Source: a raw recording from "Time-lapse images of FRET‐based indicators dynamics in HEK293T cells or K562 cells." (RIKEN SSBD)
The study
Clustered protocadherins are cell-surface adhesion proteins involved in neuronal self-recognition. The project tests FRET indicators of their binding between cells. Separately transfected live HEK293T populations were mixed and imaged 24 h later on an Olympus FV1000 confocal. Here one population expresses mouse γB2 with the donor mTurquoise2 in EC1, the other γB2 with the acceptor Venus in EC5; both lack the intracellular domain and have optimized linkers.

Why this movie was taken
It is one of a set of close-ups of single donor-acceptor contacts, made to compare original with optimized linkers and matched with mismatched pairs; this is a matched, optimized pair. Same 27.6 x 7.2 µm field twice: top, cyan, donor (405 nm excitation); bottom, yellow, acceptor excited directly at 515 nm, not a FRET channel. One plane, 60x, 0.046 µm per displayed pixel; 60 frames about 1.06 s apart, 0 to 62.8 s. Between frames 10 (9.5 s) and 11 (10.7 s), a 515 nm pulse was aimed at an undrawn 2.8 µm circle, about 57% from left and 44% from top of each panel. Lightly smoothed, fixed contrast, no drift or fading correction; the brightest donor pixels saturate.

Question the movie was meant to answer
Does donor brightness at the contact change when Venus is bleached, and if so, where and when?

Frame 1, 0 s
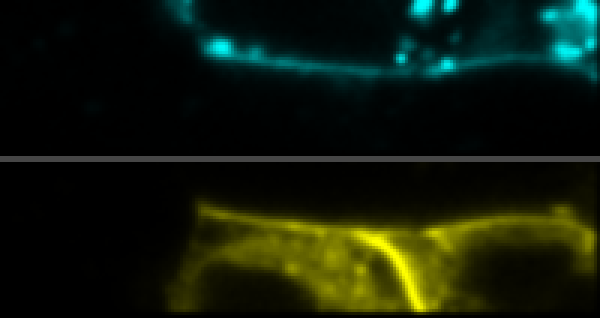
Two kinds of HEK293T cell meet here, each displaying γB2 protocadherin. In other structural work, clustered protocadherins bind across cells as antiparallel dimers through EC1-EC4, so EC1 of one molecule lies near EC4 of its partner. This should bring mTurquoise2 on EC1 close to Venus on the partner's EC5, letting Venus drain donor energy and dim the donor. Destroying Venus should then brighten the donor, but only where the proteins are bound.

At rest, the donor cell above carries γB2 along its lower membrane, and the acceptor membrane follows the same curve, so the two cells are probably apposed along most of this edge. Two acceptor cells appear to lie below, each with a dark, probably nuclear, area. The intense Venus band between them has no donor counterpart and is probably their own junction, where two Venus-bearing membranes meet and homophilic binding may concentrate γB2. Venus also fills much of their cytoplasm, probably in secretory or endocytic membranes. The donor cell's bright puncta are probably intracellular vesicles, not bound pairs.

The pulse will hit the donor-acceptor contact near the top of that junction. Venus is still intact there, and co-localization alone does not show FRET; the donor's response must.

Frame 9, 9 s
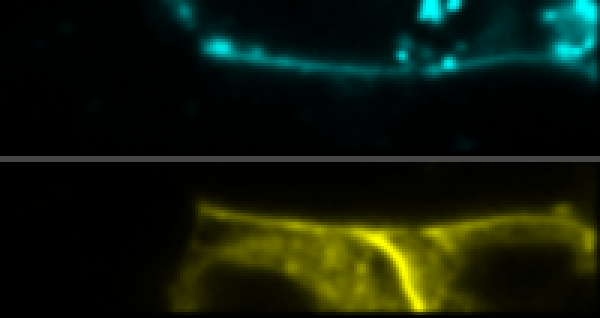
The contact stays at rest through these nine seconds, the baseline before the pulse. The γB2-bearing donor membrane keeps its shape and shows no clear brightening, the acceptor membrane still follows it, and the Venus-rich junction between the acceptor cells holds its position. Intact Venus would keep any FRET quenching of mTurquoise2 constant, so this steadiness is expected, but unbound proteins would look the same. Nor does it show that the molecules are immobile, since they could exchange within a membrane of constant brightness.

The visible movement is inside the donor cell, where the bright puncta near the contact shift by a few tenths of a micrometre and change their spacing, while the membrane beside them stays put. This supports their being vesicles, probably jostled or carried along the cytoskeleton. One drifting onto the membrane could mimic donor recovery, so a convincing FRET response should appear along the bleached membrane itself, right after the pulse.

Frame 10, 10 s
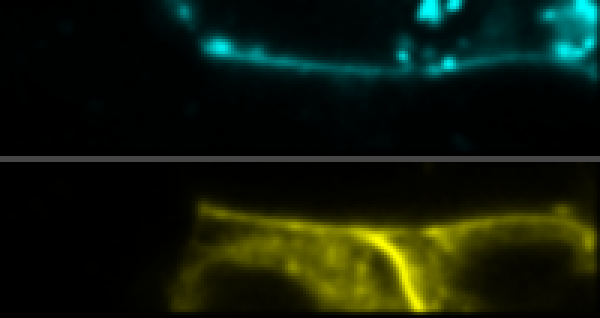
The contact is still at rest, and this is the last view before the pulse. The acceptor cell's Venus is intact along the membrane facing the donor cell and at the top of the junction between the acceptor cells, while the donor membrane opposite shows no clear change in brightness or position. Any energy transfer from mTurquoise2 to Venus therefore continues undisturbed.

The vesicle-like puncta in the donor cell make only slight shifts, in keeping with small local jostling. The nearest bright ones sit more than a micrometre outside the area to be bleached, so a vesicle would have to travel well beyond these movements to imitate donor recovery there. The target covers a smooth, fairly dim stretch of donor membrane, below saturation, so γB2-bound donor has room to brighten if losing Venus relieves quenching.

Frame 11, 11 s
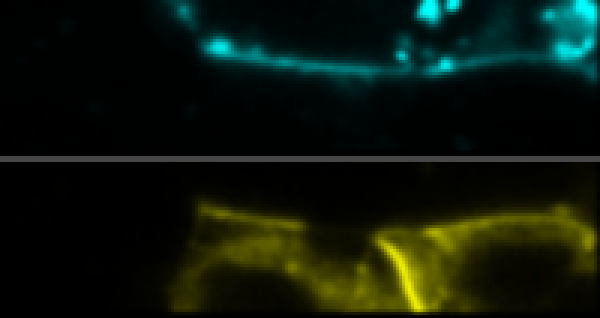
The pulse destroys nearly 90% of the Venus along about 3.7 µm of acceptor membrane, in the cytoplasm just beneath it and at the upper tip of the acceptor-acceptor junction. Within that single frame the donor membrane opposite brightens by about a third, along the same 3.7 µm, while its contact with the other acceptor cell stays level and its shape barely changes. This fits mTurquoise2 being released from quenching by Venus, so part of the γB2 here was probably bound across the two cells. Delivery of new γB2 would hardly be so fast or so well matched to the bleached stretch.

Photoconverted Venus could mimic the donor, but the bleached cytoplasm, nearly as rich in Venus as the membrane, gains only about a tenth as much signal. Cyan proteins brightened directly by yellow-exciting light gain about 10-15% in other work [PMC3072413], less than seen here. The gap has sharp ends, so γB2 there has not mixed much within about a second. Cytoplasmic Venus also dims by about a quarter just beyond the patch, perhaps because internal γB2 exchanged during the pulse or because stray light reached it.

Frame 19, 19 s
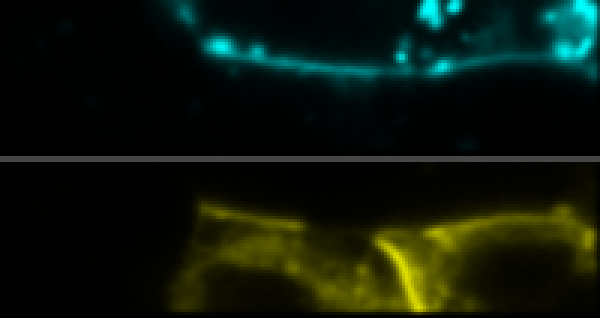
The Venus-tagged γB2 inside the acceptor cell is beginning to exchange, while γB2 at the contact hardly does. Over these eight seconds the core of the bleached cytoplasm rises from about a sixth to a little over a quarter of its former Venus, staying darkest near the junction, but the gap in the membrane keeps its sharp ends. Freely diffusing membrane proteins would probably have blurred those ends over about a micrometre by now. Something therefore probably slows γB2, and it cannot be the missing intracellular domain. Ectodomain arrays are one candidate, since γB4 without its intracellular domain forms ordered ones at contacts [PMC11830823]. Gaps also persist at mismatched contacts in the same set, so matched binding to the donor cell may not be needed.

The donor membrane opposite stays about a third brighter than before the pulse, as expected if Venus lost from bound partners is not replaced. A donor punctum at the left end of the contact brightens at 18-19 s, probably a vesicle entering focus, about 2 µm outside the bleached stretch. From about 13 s a faint donor spot also appears just beneath that end of the contact, inside the acceptor cell's outline, and begins to move inward. It could be donor γB2 taken up by the acceptor cell, or the tip of a donor protrusion.

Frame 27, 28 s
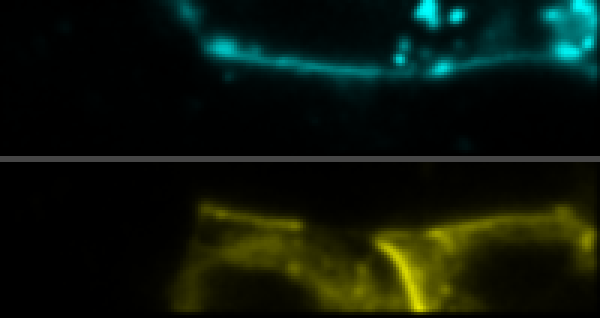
The two pools of Venus-tagged γB2 keep diverging. The bleached cytoplasm still refills, now more slowly, and its core has regained about a third of its former Venus once general fading is allowed for; a dark wedge beside the acceptor-acceptor junction hardly gains any. About 18 s after the pulse, the membrane gap and the bleached junction tip still show no clear recovery. This strengthens the case that γB2 exchanges very slowly at both contacts, although it does not separate trans binding from cis clustering. The donor membrane opposite stays about a third above its level before the pulse, consistent with its partners still lacking working Venus.

The donor punctum at the left end of the contact fades within about a second. With no visible spread of mTurquoise2 along the membrane, it probably left focus rather than fused. The faint donor spot inside the acceptor cell's outline moves about 0.3 µm farther from the contact, to roughly 1 µm inside; uptake of donor γB2 and a donor protrusion both remain possible, and it lies too far from the bleached stretch to affect the FRET reading. In the donor cell, the vesicle nearest that stretch drifts about 0.25 µm toward the membrane by 25 s, but it stays about a micrometre short of the stretch.

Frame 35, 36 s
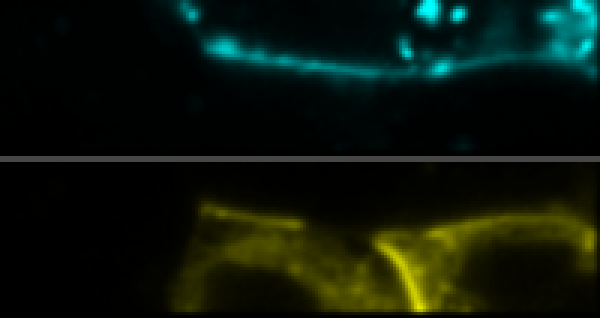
The γB2 at the contact still shows almost no exchange about 26 s after the pulse, while the acceptor cell's internal γB2 goes on exchanging, ever more slowly. The membrane gap keeps its sharp ends. The bleached cytoplasm now looks nearly even with its surroundings, but this is partly because it began as the Venus-richest region; allowing for fading, its core holds only about 37% of its former Venus. A small dark spot remains beside the bleached tip of the acceptor-acceptor junction. That spot was as bright as its neighbours before the pulse, so it probably marks bleached γB2 that stays there rather than an organelle lacking it. The donor membrane opposite stays about a third above its level before the pulse, as lasting loss of working Venus predicts.

The donor cell's vesicles keep moving: of two neighbouring puncta, the lower shifts about 0.4 µm away from the bleached stretch, fastest around 33 s, and closes on the other. They may be meeting or merely overlapping. The faint donor spot inside the acceptor outline fades by about 34 s, probably leaving focus, so its origin stays open. At the contact's far end, a bright donor patch dims late as the Venus-bearing corner opposite smooths, perhaps a local change in membrane shape, too distant to affect the FRET reading.

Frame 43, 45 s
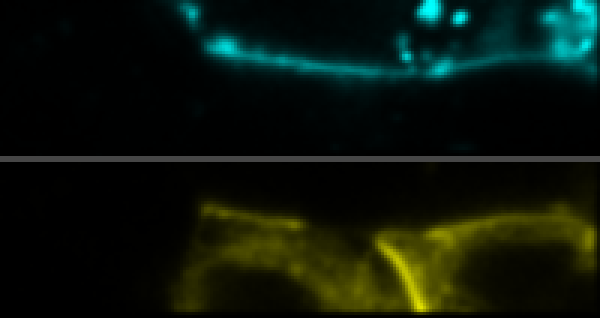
The γB2 at the contact still does not visibly exchange about 35 s after the pulse. The membrane gap keeps its ends and the bleached junction tip does not refill, while the donor membrane opposite holds its gain of about a third. Venus in the acceptor membrane beside the gap is fainter by 45 s, but so is Venus in the distant membrane and cytoplasm of both acceptor cells, by a fifth or more since the start; general fading explains this better than γB2 moving into the gap. Internal exchange continues only slowly, the bleached core having regained about 40% of its former Venus after allowing for that fading. The small dark spot by the bleached junction tip persists, again fitting bleached γB2 that stays beside the junction.

In the donor cell, the lower of the paired vesicles drops about 0.2 µm back toward the membrane and separates from its neighbour, so the two had probably only overlapped or touched. At the contact's far end, the donor patch partly brightens again from about 37 s as the Venus-bearing corner partly returns. This joint reversal supports a local change in membrane shape or height rather than FRET.

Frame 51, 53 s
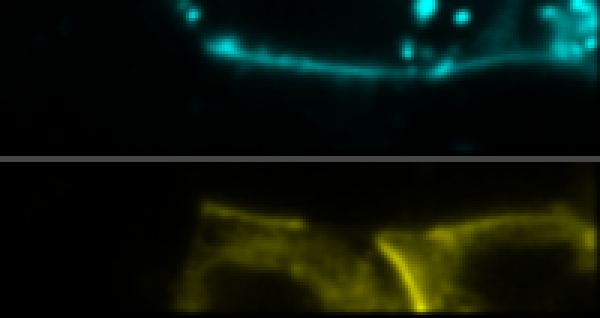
The Venus-tagged γB2 on the acceptor side still does not move into the bleached stretch, about 43 s after the pulse. The membrane gap keeps both ends, and the bleached junction tip stays dark. The donor membrane opposite shows no clear change from its post-pulse level, about a third above its level before the pulse, so mTurquoise2 probably still faces partners that cannot quench it. That steadiness does not show that donor γB2 is immobile: donor molecules could swap places, or break and re-form trans bonds, and still meet only bleached Venus. The small dark spot beside the junction tip also persists, while the rest of the bleached cytoplasm gains a little more Venus relative to its fading surroundings.

In the donor cell, the lower of the paired vesicles moves about 0.2 µm away from the membrane, mostly between 48 and 49 s, and the two become a single compact spot. Having met and parted before, they may only be overlapping again; fusion cannot be told apart at this resolution. The donor membrane below does not change with this movement, so it leaves the FRET reading intact.

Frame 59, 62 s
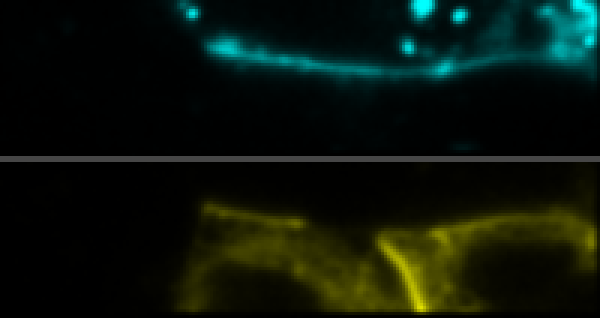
The γB2 at the contact still shows almost no net exchange near the movie's end. About 52 s after the pulse, the Venus gap in the acceptor membrane keeps both ends and the bleached junction tip has not refilled, so γB2 exchange with the surrounding membrane is very slow on this timescale. The donor membrane opposite still stands about 31-36% above its level before the pulse, as expected if its bound partners lack working Venus. The answer to the experiment is therefore yes: mTurquoise2 brightens by about a third, along the bleached stretch, within one frame, and stays bright. Two other matched contacts in the same set brighten by about a quarter at the pulse, whereas three mismatched ones show no comparable local step, so most of this gain probably depends on matched binding.

In the donor cell, the merged vesicle spot stays compact and drifts about 0.2 µm farther from the membrane, which leaves fusion or close association possible. A faint punctum beneath it fades around 56 s without a clear gain in the membrane, so it probably left focus; it lies outside the bleached stretch.

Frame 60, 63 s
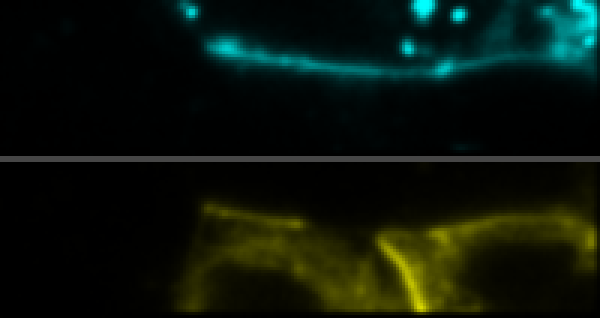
The contact does not change visibly in this last second. Venus-tagged γB2 still has not refilled the bleached acceptor membrane or junction tip about 52 s after the pulse, and the donor membrane opposite keeps its brightness and shape. The faint differences along it are no larger than frame-to-frame flicker, and the nearby vesicle barely shifts, so no late delivery of γB2 is seen.

The final state is therefore a lasting loss of Venus facing a steady donor, as expected if bound mTurquoise2 remains unquenched. The gap shows little net entry of unbleached γB2, but molecules could still move or swap partners within the bleached stretch. Its end at the acceptor-acceptor junction is also a cell boundary, so the opposite end, within one continuous membrane, is the cleaner sign of slow lateral exchange.

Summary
Two HEK293T populations display γB2 protocadherin lacking its intracellular domain. When γB2 molecules bind across cells, mTurquoise2 on the donor cell should lie close enough to Venus on its partner to lose energy to it, so destroying Venus should brighten bound donor. From 0 to 9.5 s the donor and acceptor membranes follow the same curve and the donor holds steady. By 10.7 s the pulse has destroyed nearly 90% of the Venus along about 3.7 µm of acceptor membrane, much of it in the cytoplasm beneath, and the tip of the acceptor-acceptor junction. Within that frame the donor membrane opposite brightens by about a third along the same length and stays 31-40% above baseline to 62.8 s. Meanwhile the acceptor cell's internal γB2 exchanges, fast at first and then slowly; after allowing for fading, the core of the bleached cytoplasm regains only about half its Venus by the end. The membrane gap keeps its ends throughout, showing little net entry of unbleached γB2. Donor vesicles move and regroup without visibly feeding the bleached stretch.

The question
Yes: mTurquoise2 brightens by about 33% along the donor membrane facing the bleached Venus, between frames 10 (9.5 s) and 11 (10.7 s), more than twenty times the baseline flicker. Donor facing the other, unbleached acceptor cell does not step up. The gain persists at 28, 53 and 62.8 s, as expected if bound partners stay without working Venus. It implies that Venus had been draining roughly a quarter of the donor signal here, averaged over bound and unbound γB2. Two other matched contacts in the set gain about 23-26% at the pulse. Two mismatched ones change by less than 1%; a third shows up to 8%, spread along a moving membrane. The same pulse therefore does not brighten donor that much by itself, and relief of binding-dependent FRET is the best reading. Limits remain: there are few contacts, no drift or fading correction, and Venus outside the bleached area fades by about 30%, so slow donor changes beside the gap are hard to read.

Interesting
1. γB2 in the acceptor membrane scarcely refills the gap in 52 s, while internal γB2 partly exchanges within tens of seconds. Extracellular binding could slow it without the intracellular domain; γB4 lacking that domain forms ordered arrays at contacts [PMC11830823]. Yet gaps at mismatched contacts in this set also persist, so matched binding to the donor cell may not be needed, leaving cis clustering or generally slow diffusion. I am fairly sure of the slow exchange, less of its cause. Bleaching free membrane, or contacts of cis- or trans-binding mutants, would test this.

2. Venus-tagged γB2 is brightest where the two acceptor cells meet, and the junction's bleached tip does not refill. Homophilic binding may concentrate and retain it, though two overlapping membranes explain some brightness. Confidence is moderate; a non-adhesive membrane marker and two-colour acceptor cells would help.

3. A faint donor spot appears just beneath the contact at about 13 s, moves about 0.5 µm into the acceptor outline by 29 s and fades by about 34 s. It could be γB2 taken up from the donor cell, as VE-cadherin is between endothelial cells [PMC3946293], or a donor protrusion. Confidence is low; z-stacks with endosome and donor-membrane markers, with and without blocked endocytosis, could distinguish these.

